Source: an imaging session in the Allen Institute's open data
# Same picture, different cells: a wandering eye reshuffles deep visual cortex

A head-fixed mouse is shown the same photograph every three quarters of a second. One neuron in its visual cortex answers flash after flash while another stays quiet. Then the eye jumps sideways and the two trade places, although nothing on the screen has changed.

That exchange is the most striking feature of this recording from the deep part of primary visual cortex (V1). The mouse knew the pictures well and had no task to do. For about half of the cells that responded to a picture, the response depended on where the eye happened to point. In the 20 strongest cells, about a fifth of what looks like unreliability followed the eye, probably as an orderly report of a retinal image that keeps shifting. Arousal had a separate effect, strengthening most cells' responses to their preferred pictures.

## The circuit and the experiment

V1 receives the retinal image through the thalamus, and each of its neurons analyses a limited patch of that image, its receptive field. The 179 excitatory neurons studied here lay 375 micrometres below the surface, in a field of about 350 by 400 micrometres. That is probably the upper part of layer 5, near layer 4, though the layer was not confirmed. Layer 5 is known to pool input from the layers above and to send the result to other cortical areas and to subcortical targets.

The cells made the calcium indicator GCaMP6f and were imaged 31 times a second for 75 minutes in the Allen Institute's Visual Behavior project. The mouse, a 97-day-old male, had been trained to lick when a repeating picture changed, and had seen these eight pictures in 12 earlier sessions. This was its first passive session, with no lick spout or reward. For an hour, pictures appeared for 250 ms with 500 ms of grey between them. The picture changed 355 times and 187 flashes were omitted. Five minutes of grey came before and after, and ten repeats of a 30-second film closed the session.

The mouse ran during only 10% of flashes, and picture changes did not measurably widen its pupil. Its eye, however, made 322 rapid horizontal jumps, or saccades, during the hour. Eye position ranged over about 13% of the eye's width, an uncalibrated measure that would be roughly 14 to 23 degrees for a typical eye and camera.

Responses below are percentage rises in a cell's fluorescence after removing the glow of the neuropil, the surrounding mesh of axons and dendrites. All measurements come from this one session in one mouse.

## 1. Each picture recruits a small, scattered group

Half of the cells, 89 of 179, responded to at least one picture with a reliable average rise of 1% or more. Of these, 56 responded to only one, and each picture recruited between 7 and 25 cells. The count depends on the threshold, reaching 127 cells at 0.5%. Preferences were stable: 81 of the 89 had the same favourite in both halves of the hour. From a single flash, the population identified the picture on 85% of held-out trials, where chance is 12.5%.

Neighbours were no more alike than distant cells. Pairs 20 to 50 micrometres apart shared a favourite 15% of the time, and pairs more than 200 micrometres apart did so about as often. This matches the intermingled arrangement known in mouse V1.

The quiet cells were mostly capable of responding. The film drove 120 cells repeatably, including 57 of the 90 that ignored the pictures. Eight photographs probably contain too few features to suit most receptive fields. The cells may also have habituated to them, but no unfamiliar pictures were shown to test that.

## 2. Eye position helps decide which cells answer

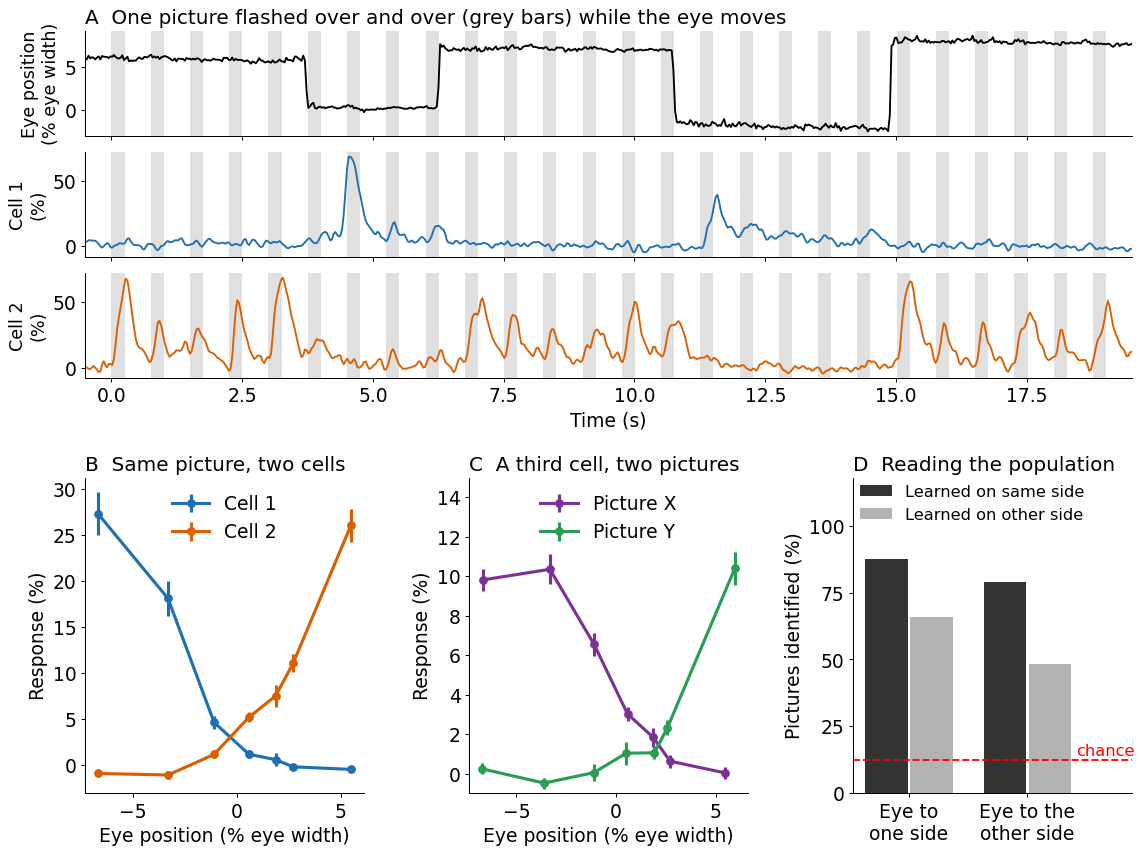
The two cells in panels A and B were both driven by the same photograph. With the eye in the third of its positions furthest to one side, the first cell rose by 21% and the second not at all. In the opposite third, the first was silent and the second rose by 19%.

These are among the clearest cases, but the effect was widespread. Eye position influenced 48 of the 89 responsive cells beyond what pupil size, running, elapsed time, stimulus history and sideways brain movement could explain. A second measure, spiking inferred from the calcium signal, gave a lower count of roughly 40. Among the 48, the response on a cell's poorer side was typically a fifth of that on its better side. One side favoured 31 cells and the other 17.

Eye position alone predicted an average of 10% of the flash-to-flash variance in responsive cells on held-out trials, against 4% for pupil size and running together. With the other influences accounted for, the shares were closer, 6% and 4%. The eye's influence was uneven. Alone it explained only 3% in the median cell, but more than 20% in 21 cells and 60% in the best.

The switch was immediate. When a saccade interrupted a run of one picture, and a cell's behaviour in other runs predicted a sizeable change, its very next response moved in the predicted direction 87% of the time. Slow drift cannot do that.

Brain movement is a more serious rival, because the tissue's position tracked the eye's (correlation 0.57), presumably as the mouse changed posture. Head-fixed mice are known to couple saccades with attempted head turns (Zahler and colleagues, 2021). Tissue shifts of similar size without a change of gaze, however, did not disturb picture identification. A cell slipping out of focus should also lose all its responses together. The cell in panel C instead swapped one favourite picture for another. Of ten cells sensitive to eye position for two or more pictures, three preferred opposite sides for different pictures.

The picture itself also mattered. Among cells preferring four of the pictures, grouped after the fact, 42 of 50 depended on eye position. Among cells preferring the other four, only 6 of 39 did. On a blank screen, eye position altered the sensitive cells about a twentieth as much as it altered their picture responses.

The likely mechanism is simple. Receptive fields move with the eye, so a saccade slides an edge out of one cell's field and into another's. As a guess, the four tolerant pictures have horizontal structure or uniform texture at this spot, so that a sideways shift changes little. The pictures and receptive fields were not available to check.

## 3. The population code only partly survives a shift of gaze

The pattern of activity evoked by a picture was highly repeatable when the eye stayed on one side, with a correlation of 0.92 between independent sets of trials. Across sides it fell to 0.61 on average, still far above the 0.1 or less between different pictures. Two pictures kept their patterns almost intact across sides (0.8 to 0.9), while two others evoked almost entirely new ones (about 0.2).

A readout that learned the pictures with the eye on one side identified 83% of new flashes on that side, but only 57% on the other (panel D). The gap remained in the resting mouse at similar pupil sizes, 80% against 53%. A readout that learned from both sides recovered to 81%. Picture identity is therefore available at either eye position, but it is carried partly by different cells. Even after long training, some pictures have no fixed signature in this deep population. A downstream area would have to pool several versions or rely on the tolerant cells.

The moving eye also makes cells appear coupled. Among strongly position-sensitive cells driven by the same picture, pairs favouring the same side fluctuated together from flash to flash (correlation 0.41), while pairs favouring opposite sides fluctuated in opposition (−0.17). With eye position accounted for, these values became 0.27 and 0.04. What might have been taken for mutual inhibition needed no connection between the cells.

## 4. Responses surge around a saccade, starting before the eye moves

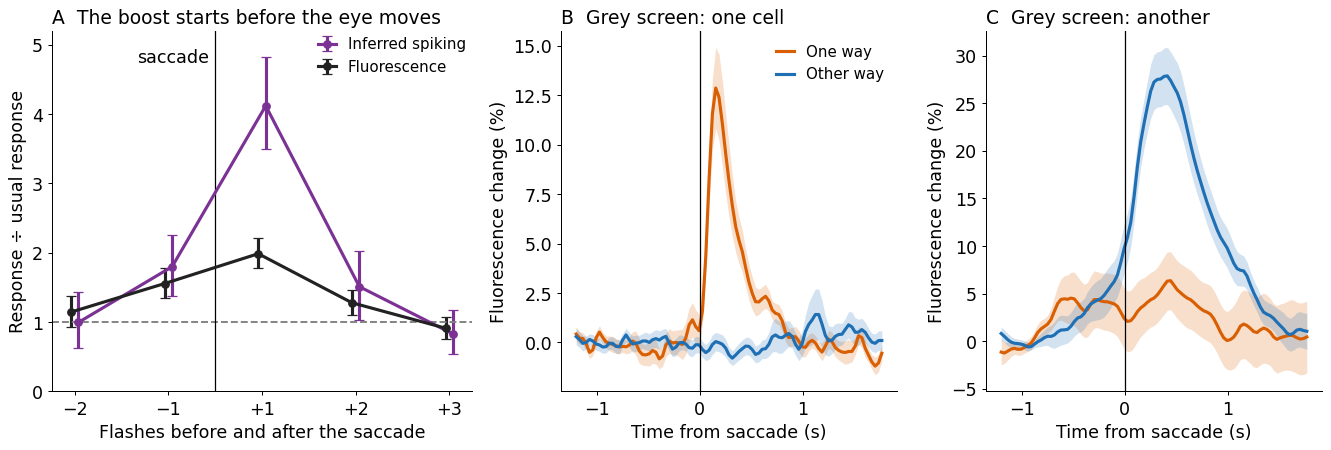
Responses weakened with repetition, as is usual in this task. In cells tuned to the picture, the first flash after a change evoked 1.3 times the response to the next two flashes. The first flash after an omission evoked 1.4 times. Such adaptation has been proposed to serve as the short-term memory that lets mice detect changes, through depression of recently used synapses (Hu and colleagues, 2021).

A similar boost accompanied eye movements, with no change on the screen. After 70 saccades made in the grey gap between identical pictures, the first response was 1.8 times the next two (95% interval 1.5 to 2.0). Inferred spiking gave larger ratios that were similar for the two events: 3.1 after a saccade and 2.8 after a picture change. Cells that the new eye position favoured overshot twofold before settling.

The boost began too early for the shifted image to be its only cause. Around 55 well-separated saccades, the last flash before the eye moved already evoked about 1.5 times the usual response for that picture and eye position. The first flash afterwards evoked 2.0 times (panel A, with 95% intervals). Inferred spiking showed a steeper step, from 1.8 to 4.1 times. The boost was as large for the four tolerant pictures as for the others, and brief pupil dilations with no saccade gave a 1.5-fold boost of their own. A burst of arousal probably starts the surge, and a shifted image arriving through rested synapses may add to it. Either way, a strong response in these cells does not by itself mean that the picture has changed.

Some cells responded to saccades with no picture present. Across 73 saccades on the grey screen, about 15 cells were activated (8 to 22, depending on the criterion). Four to eight of them preferred one direction, both there and during the picture hour. Of the four clearest, two favoured each direction (panels B and C show one of each), and tissue shifts without a saccade moved them far less. Electrical recordings have shown that mouse V1 receives a direction-specific, non-visual saccade signal from the pulvinar nucleus of the thalamus (Miura and Scanziani, 2022). These cells may carry it, though the moving edges of the screen or accompanying body movements could also drive them. Such a signal could help the circuit distinguish its own eye movements from changes in the world.

## 5. Arousal strengthens the cells that are tuned to the picture

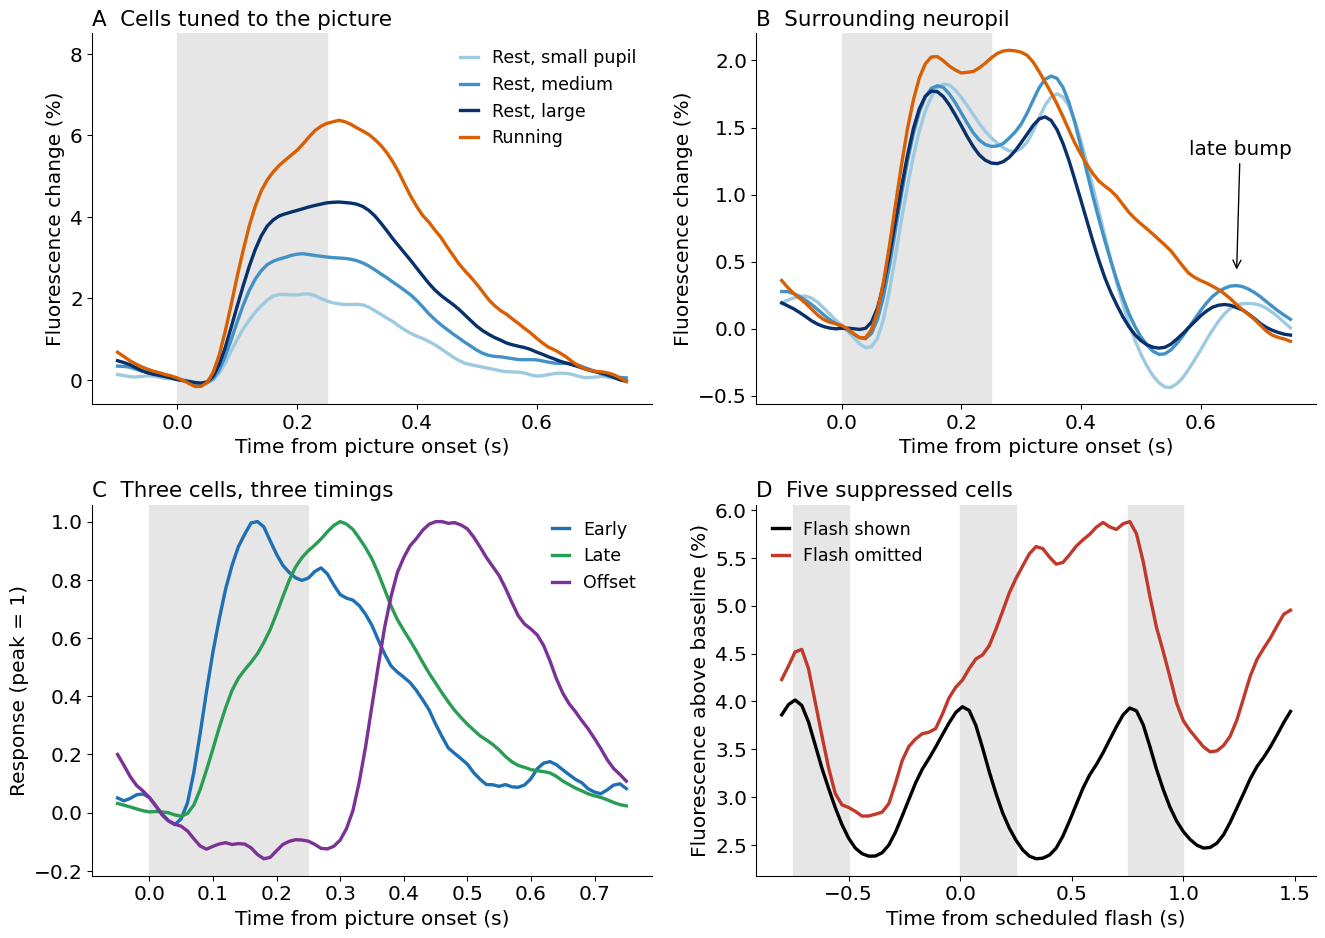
Even in the resting mouse, tuned cells responded twice as strongly to repeated pictures when the pupil was in its largest third as in its smallest. During running they responded 2.8 times as strongly (panel A). The same steps appeared in each half of the hour and with the eye near its central position. Arousal pushed most responsive cells the same way: 70 of the 89 tended to grow with pupil size. Picture identification improved accordingly, from 76% with a small pupil to 84%, 91% and finally 98% during running.

The gain was selective. Only about a tenth of the cells were tuned to any given picture, and the rest shifted slightly towards suppression as arousal rose. Averaged over all 179 cells, the response therefore grew only 1.2-fold from small to large pupil, or 1.6-fold in inferred spiking. The neuropil, which also pools many neurons, changed little (panel B). Its response was 1.4% at all three resting pupil sizes and 1.9% during running, an increase seen mostly in the first half of the hour.

Arousal thus made the tuned cells stand out from the rest. Acetylcholine, noradrenaline and changes in inhibition are known routes for such an effect. This recording cannot tell whether it arises here or is inherited from the cells' inputs, and a wider pupil also admits more light.

State did change the neuropil's time course. At rest it peaked three times, about 170, 350 and 660 ms after picture onset. The first two peaks fit the picture's appearance and disappearance. The third, about 0.3% high, arose while the screen was blank and vanished during running. It may be a rebound from inhibition. Familiar stimuli can evoke a roughly 5 Hz oscillation in V1 (Gao and colleagues, 2021), but this bump came too late for that rhythm, about 310 ms after the second peak. No fourth peak followed when the next flash was omitted.

## 6. Cells differ in speed, and a few prefer the gaps

The 51 most strongly driven cells reached half their peak at a median of about 100 ms after picture onset, with most between 90 and 150 ms (panel C). These times include the indicator's own delay. The cells' average delays were very repeatable, with a rank correlation of 0.91 between separate sets of trials. They also depended on the picture. All nine cells preferring one picture reached half-peak within about 105 ms, whereas the four preferring another took 130 to 185 ms. Stronger responses were not reliably faster (correlation −0.1). The delays may reflect which features each picture places in a receptive field, and need not imply a chain of connections.

Another phase of activity followed the picture's disappearance, when 23 cells brightened, some of them recovering from suppression. The six clearest reached half-peak about 100 ms after offset, the same delay as onset responses. They probably treat the return to grey as a visual event of its own.

Only five cells were convincingly suppressed, meaning that they were less active during a flash than during an omitted flash in both fluorescence and inferred spiking (panel D). Their inferred spiking fell by 45 to 96%. All five were among the most active quarter of the population, and four were more active during running. Suppression is hard to see in nearly silent cells, so five is a lower bound.

Cells of this kind account for what little happened during omissions. The population gave no burst when a picture failed to appear. Just four cells brightened reliably. Two belonged to the suppressed group, and the other two also dipped after ordinary flashes. Their activity was already climbing during the grey gap and stayed high or kept rising when no picture arrived to cut it off. Recovery from picture-driven inhibition could explain this, without a signal of violated expectation. Electrical recordings in this task likewise found uninterrupted ramps in visual cortex during omissions (Nitzan and Buzsáki, 2025).

## 7. One giant discharge, followed by abrupt arousal

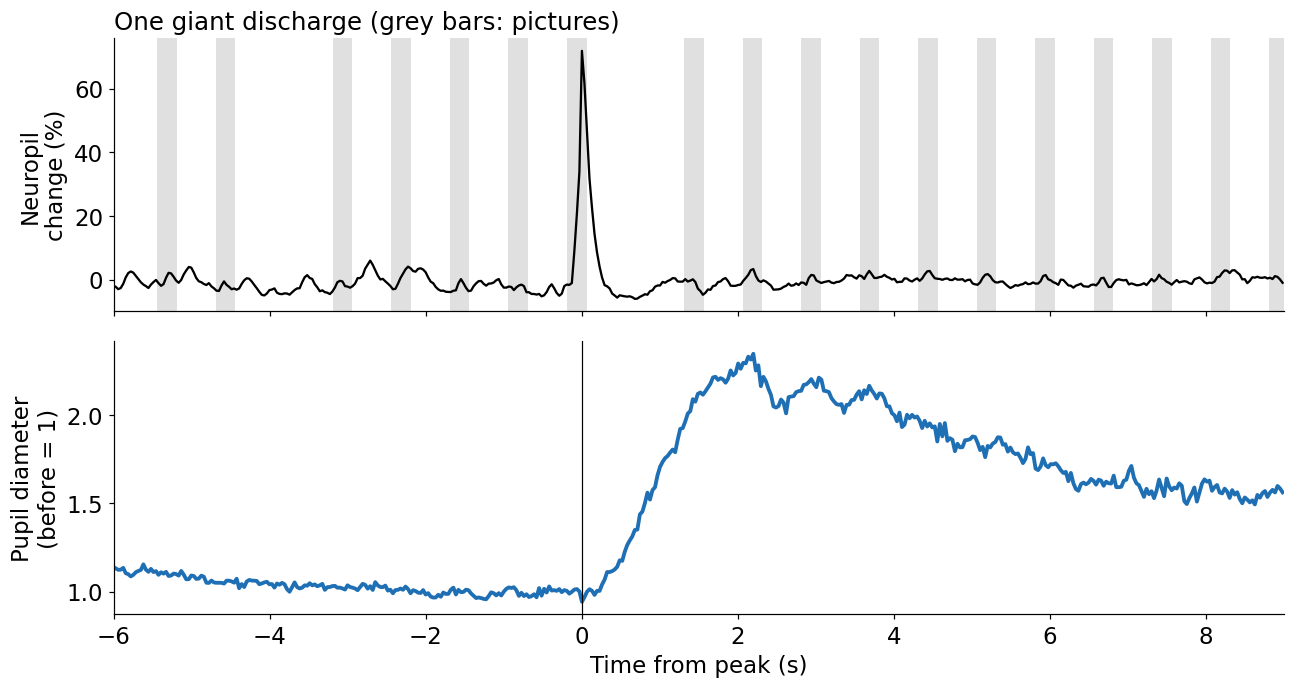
Forty-one minutes into the session, during an ordinary flash, the neuropil across the whole field brightened by 72%. The event lasted about 120 ms at half height. Nothing else in the session exceeded 15%. The tissue moved sideways by only about 2 micrometres, and the rise scaled with each region's resting fluorescence, which argues against stray light. Cell bodies seem to have taken little part: only two remained clearly above their surroundings a quarter of a second later.

Just beforehand, the pupil was within the smallest 2% of its sizes, suggesting drowsiness. It then widened 2.3-fold in 2.2 seconds while the wheel stayed still. The next flash happened to be omitted, but other omissions widened the pupil by less than 1% on average.

The event resembles the brief epileptiform discharges described in some mice carrying this indicator gene, including one of five mice of this genotype (Steinmetz and colleagues, 2017). Those discharges typically recur several times a minute or more, but often fail to reach visual cortex and can appear mainly in the neuropil. A plausible guess is that one invaded V1 during a drowsy moment and roused the animal. A single event without an electrical recording cannot establish that, and others may have occurred outside the field. It is excluded from the response measurements above.

## What this circuit does

In this mouse, deep V1 represented familiar pictures with small, intermingled groups of cells that appeared to stay tied to the retinal image. The picture and the eye's position together chose which cells responded. Recent stimulation and arousal set how strongly they did so. Whether the eye wanders this much when the mouse is working for reward, and whether its saccades then cause false reports of change, are questions that a passive session cannot answer.

